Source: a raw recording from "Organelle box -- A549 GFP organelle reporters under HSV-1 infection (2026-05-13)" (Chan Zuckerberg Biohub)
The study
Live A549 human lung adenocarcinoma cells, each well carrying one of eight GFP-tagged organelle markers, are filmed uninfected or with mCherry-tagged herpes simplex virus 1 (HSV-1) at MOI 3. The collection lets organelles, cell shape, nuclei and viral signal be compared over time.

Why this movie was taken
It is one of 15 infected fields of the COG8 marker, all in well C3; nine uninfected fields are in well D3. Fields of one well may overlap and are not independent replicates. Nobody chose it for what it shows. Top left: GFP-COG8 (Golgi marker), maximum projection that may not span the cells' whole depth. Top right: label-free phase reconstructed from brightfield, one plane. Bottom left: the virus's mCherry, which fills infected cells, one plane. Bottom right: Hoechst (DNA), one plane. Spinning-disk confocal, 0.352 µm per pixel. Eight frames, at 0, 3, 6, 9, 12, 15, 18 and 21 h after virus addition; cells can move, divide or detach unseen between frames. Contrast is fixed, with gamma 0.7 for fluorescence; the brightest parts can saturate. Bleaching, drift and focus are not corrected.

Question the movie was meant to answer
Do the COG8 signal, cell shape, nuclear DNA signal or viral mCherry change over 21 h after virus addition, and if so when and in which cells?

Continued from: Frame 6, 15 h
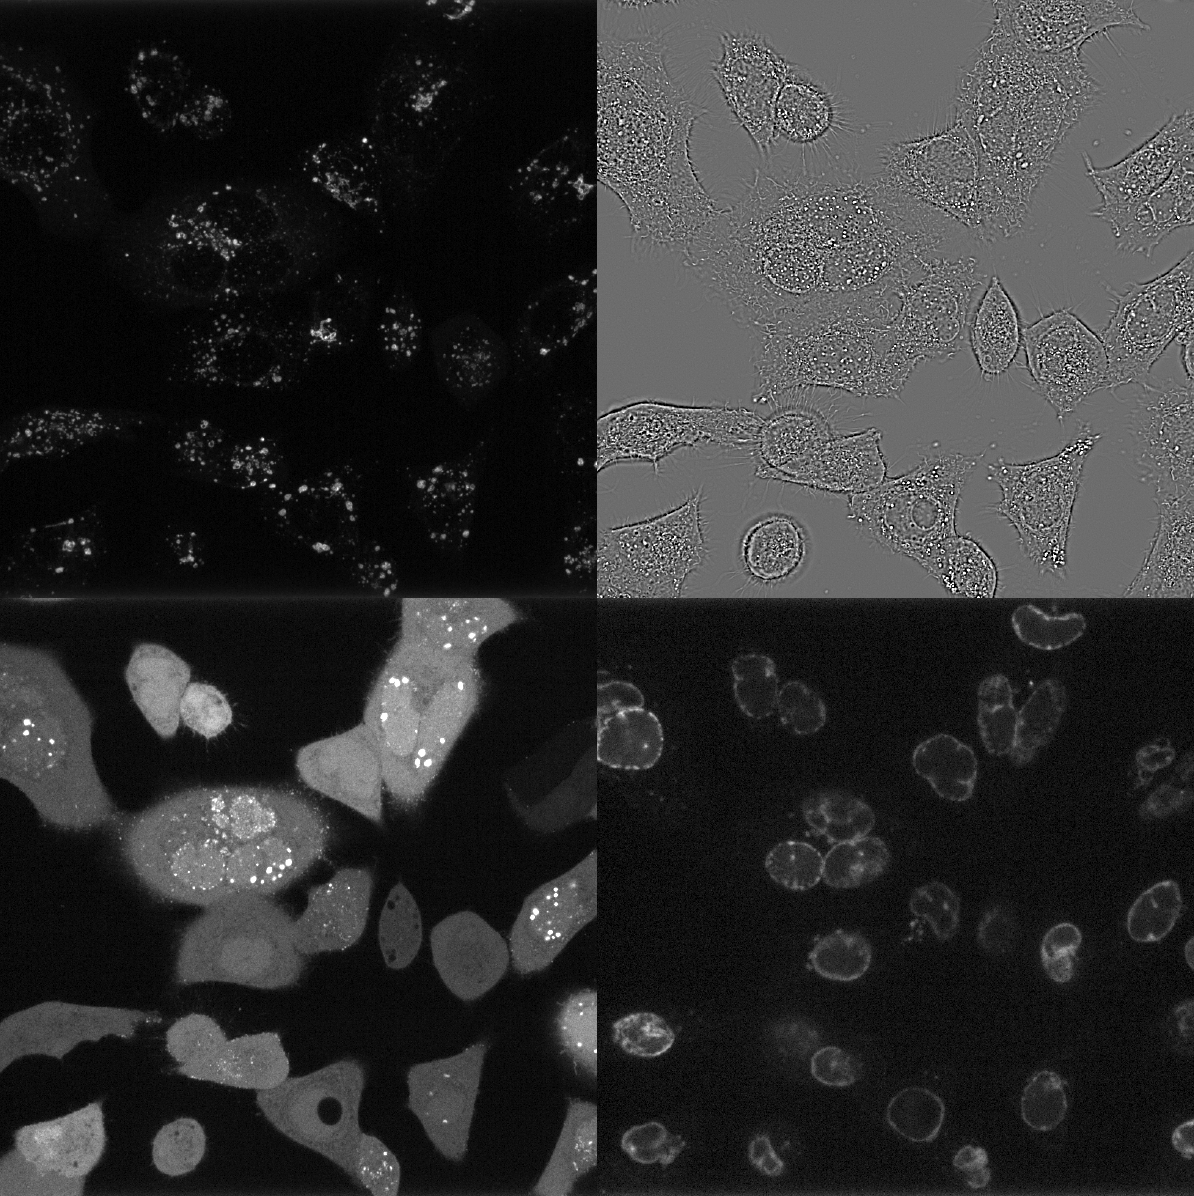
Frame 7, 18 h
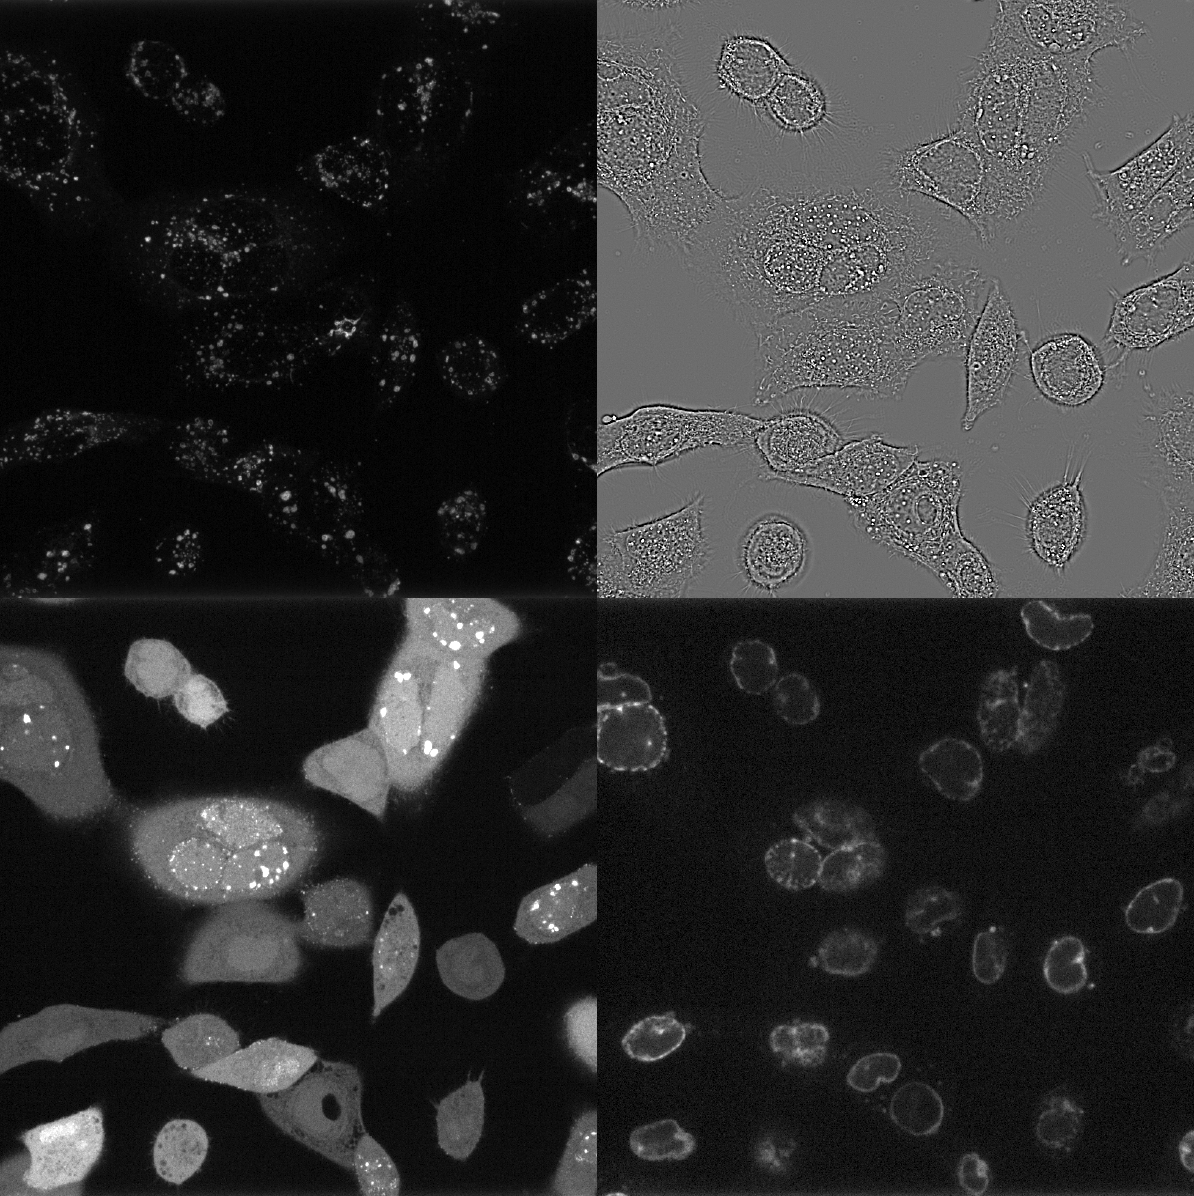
The infection is still maturing in late-starting cells while earlier ones lose their hold on the substrate. The spindle-shaped cell, faint at 15 h, has brightened more than twofold and now shows small nuclear mCherry spots, so it is following the earlier cells' sequence. In the lower touching pair, the late-starting neighbour has kept rising and is now clearly the brighter, while its partner has barely changed; their sharp border shows two separate cytoplasms. In the fused-looking cell, the upper nucleus's separate bodies have merged into one granular mass, and spots along another nucleus's rim have enlarged, consistent with continued coalescence.

Both upper-left cells are now rounded, and three cells on the right have contracted, one trailing retraction fibres, probably from weakened adhesion. COG8 has broken from a cluster into scattered pieces in the lower rounded cell, whose cytoplasm also shows mCherry-free holes, possibly vacuoles. Yet the spotted cell beside the spindle holds its regathered Golgi in one branching loop, so dispersal remains unsynchronised.

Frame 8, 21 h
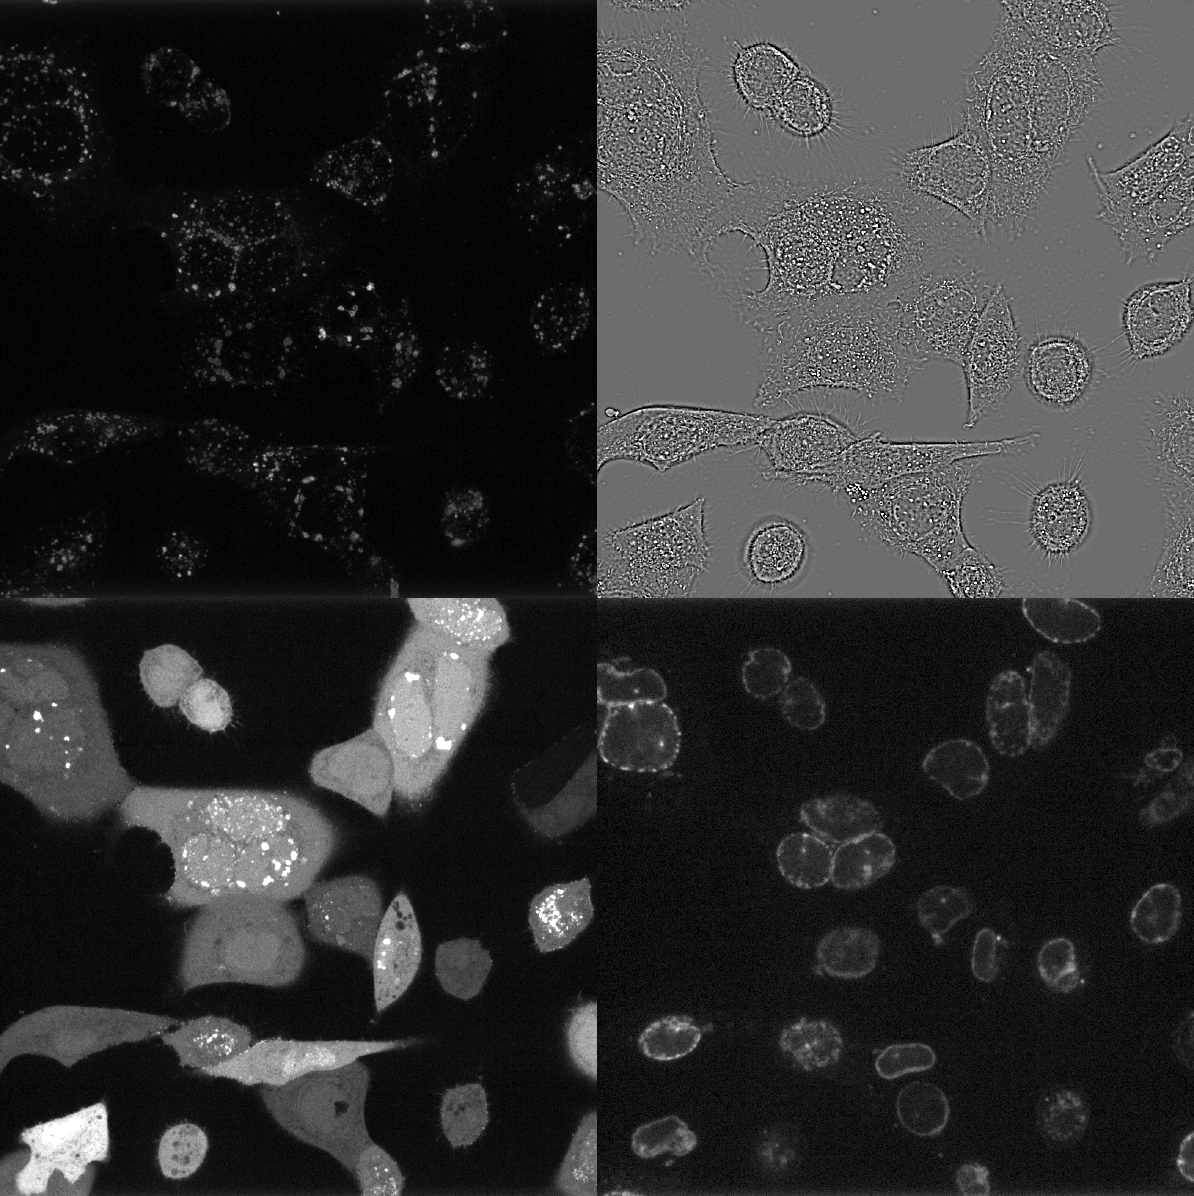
The infection is now breaking up a Golgi that had held together through 18 h: in the spotted cell beside the spindle, the regathered COG8 cluster has come apart into separate bodies around the nucleus, spreading almost twice as widely. In the fused-looking cell, the pieces have spread more finely and partly trace the borders between its nuclei. HSV-1 is known to fragment and disperse Golgi proteins in other cell lines (reviewed in PMC5572415); one possible cause is loss of microtubules, which the viral protein ICP0 can dismantle (PMC2882321).

Nuclear mCherry spots have multiplied in the contracting right-hand cell and in the dimmer of the lower touching pair, and have enlarged in the spindle cell. In the top-edge nucleus, however, a few large spots have given way to many small ones, so coalescence is not universal, though a different optical slice could contribute.

Adhesion changes also diverge. The fused-looking cell has opened a rounded, scalloped notch about 25 µm across in its spread margin, while an arm above the notch now reaches the left-edge cell; the margin probably pulled back between points that still held. The brighter touching cell has stretched out a long process, so strong viral expression does not stop shape change. The mCherry-free body in the lower-edge nucleus has shrunk back to about 5 µm. The brightest lower-left cell has gained still more mCherry. No followed cell has visibly lysed by 21 h.

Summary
HSV-1 replicates in the nucleus and uses Golgi-related membranes to build its envelope, while COG normally keeps Golgi enzymes in place. At 0 h most cells were flat, with compact COG8-marked Golgi and oval nuclei. Between 3 and 6 h the layer retracted, mCherry became detectable in at least five cells, and DNA had moved to the rim in several nuclei. Most cells were positive by 9 h. Rim-concentrated DNA was widespread by 12 h, consistent with growing replication compartments, and mCherry gathered into nuclear spots or rings. Some of these bodies enlarged or merged, while others became more numerous.

Golgi clusters and rings broke into scattered pieces mainly between 9 and 21 h, at different times in different cells; one cell's pieces gathered again at 15 h before dispersing. Dispersal could interfere with protein processing, but function was not measured. Rounding was sometimes reversible. Three cells probably fused by 6 h; the large multinucleate cell stayed mostly flat while both upper-left cells rounded. No followed cell visibly lysed.

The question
Yes, all four features change. mCherry is absent at 0 and 3 h, uneven at 6 h and widespread by 9 h, with a few cells still weak at 21 h. Cells cover nearly 80% of the field at 3 h and about 60% from 6 h on, while two uninfected fields become confluent. The area-weighted COG8 patch falls from about 50 µm² at 0–6 h to 16 µm² at 12 h and under 10 µm² from 15 h; in the uninfected fields it stays near 35–60 µm². Total COG8 signal falls by about 60%, against 0 and 25% in those fields, whose cells also multiply, so loss per cell is less certain. Nuclei with DNA mainly at the rim rise from about one in five at 6 h to most at 12 h, but stay at one in five or fewer in uninfected fields from 12 to 21 h. Another infected area of the well behaves alike. Retraction, Golgi fragmentation and DNA rims thus go with infection, although each condition is one well. Hoechst dims in uninfected wells too, so its overall decline is not a viral effect. Some cells changed before detectable mCherry, and one had a DNA rim at 0 h.

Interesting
1. Nuclei that appear to share cytoplasm carry different mCherry bodies: at 12 h one has rings while its neighbours have spots, and they still differ at 21 h. Compartment maturation may be controlled within each nucleus. The difference is clear; the cause is uncertain. Z-stacks with ICP8 and labelled viral DNA would test it.

2. The three-nucleus territory is already joined at 6 h, while its mCherry is weak. At 3 h its third nucleus lay in a separate cell with its own Golgi and little diffuse COG8, so fusion probably occurred between 3 and 6 h. Incoming virions may have triggered it before much new glycoprotein was made, although early expression is possible. Some uninfected cells are multinucleate too. The mechanism is a guess. Mixing two cytoplasmic dyes, with and without a protein-synthesis inhibitor, would test it.

3. Several cells develop round mCherry-free cytoplasmic holes, including the spindle cell from 15 h, and one has a larger DNA-poor body within its nuclear outline that grows to about 10 µm at 15 h and shrinks by 21 h. Human cells lacking COG subunits accumulate enlarged endolysosomes (PMC6616090), so the cytoplasmic holes could follow from disturbed COG; lipid droplets or other vacuoles are alternatives. The holes are clear, their identity unknown. LAMP1, dextran and lipid-droplet labels, with a nuclear-envelope marker for the large body, would distinguish these.

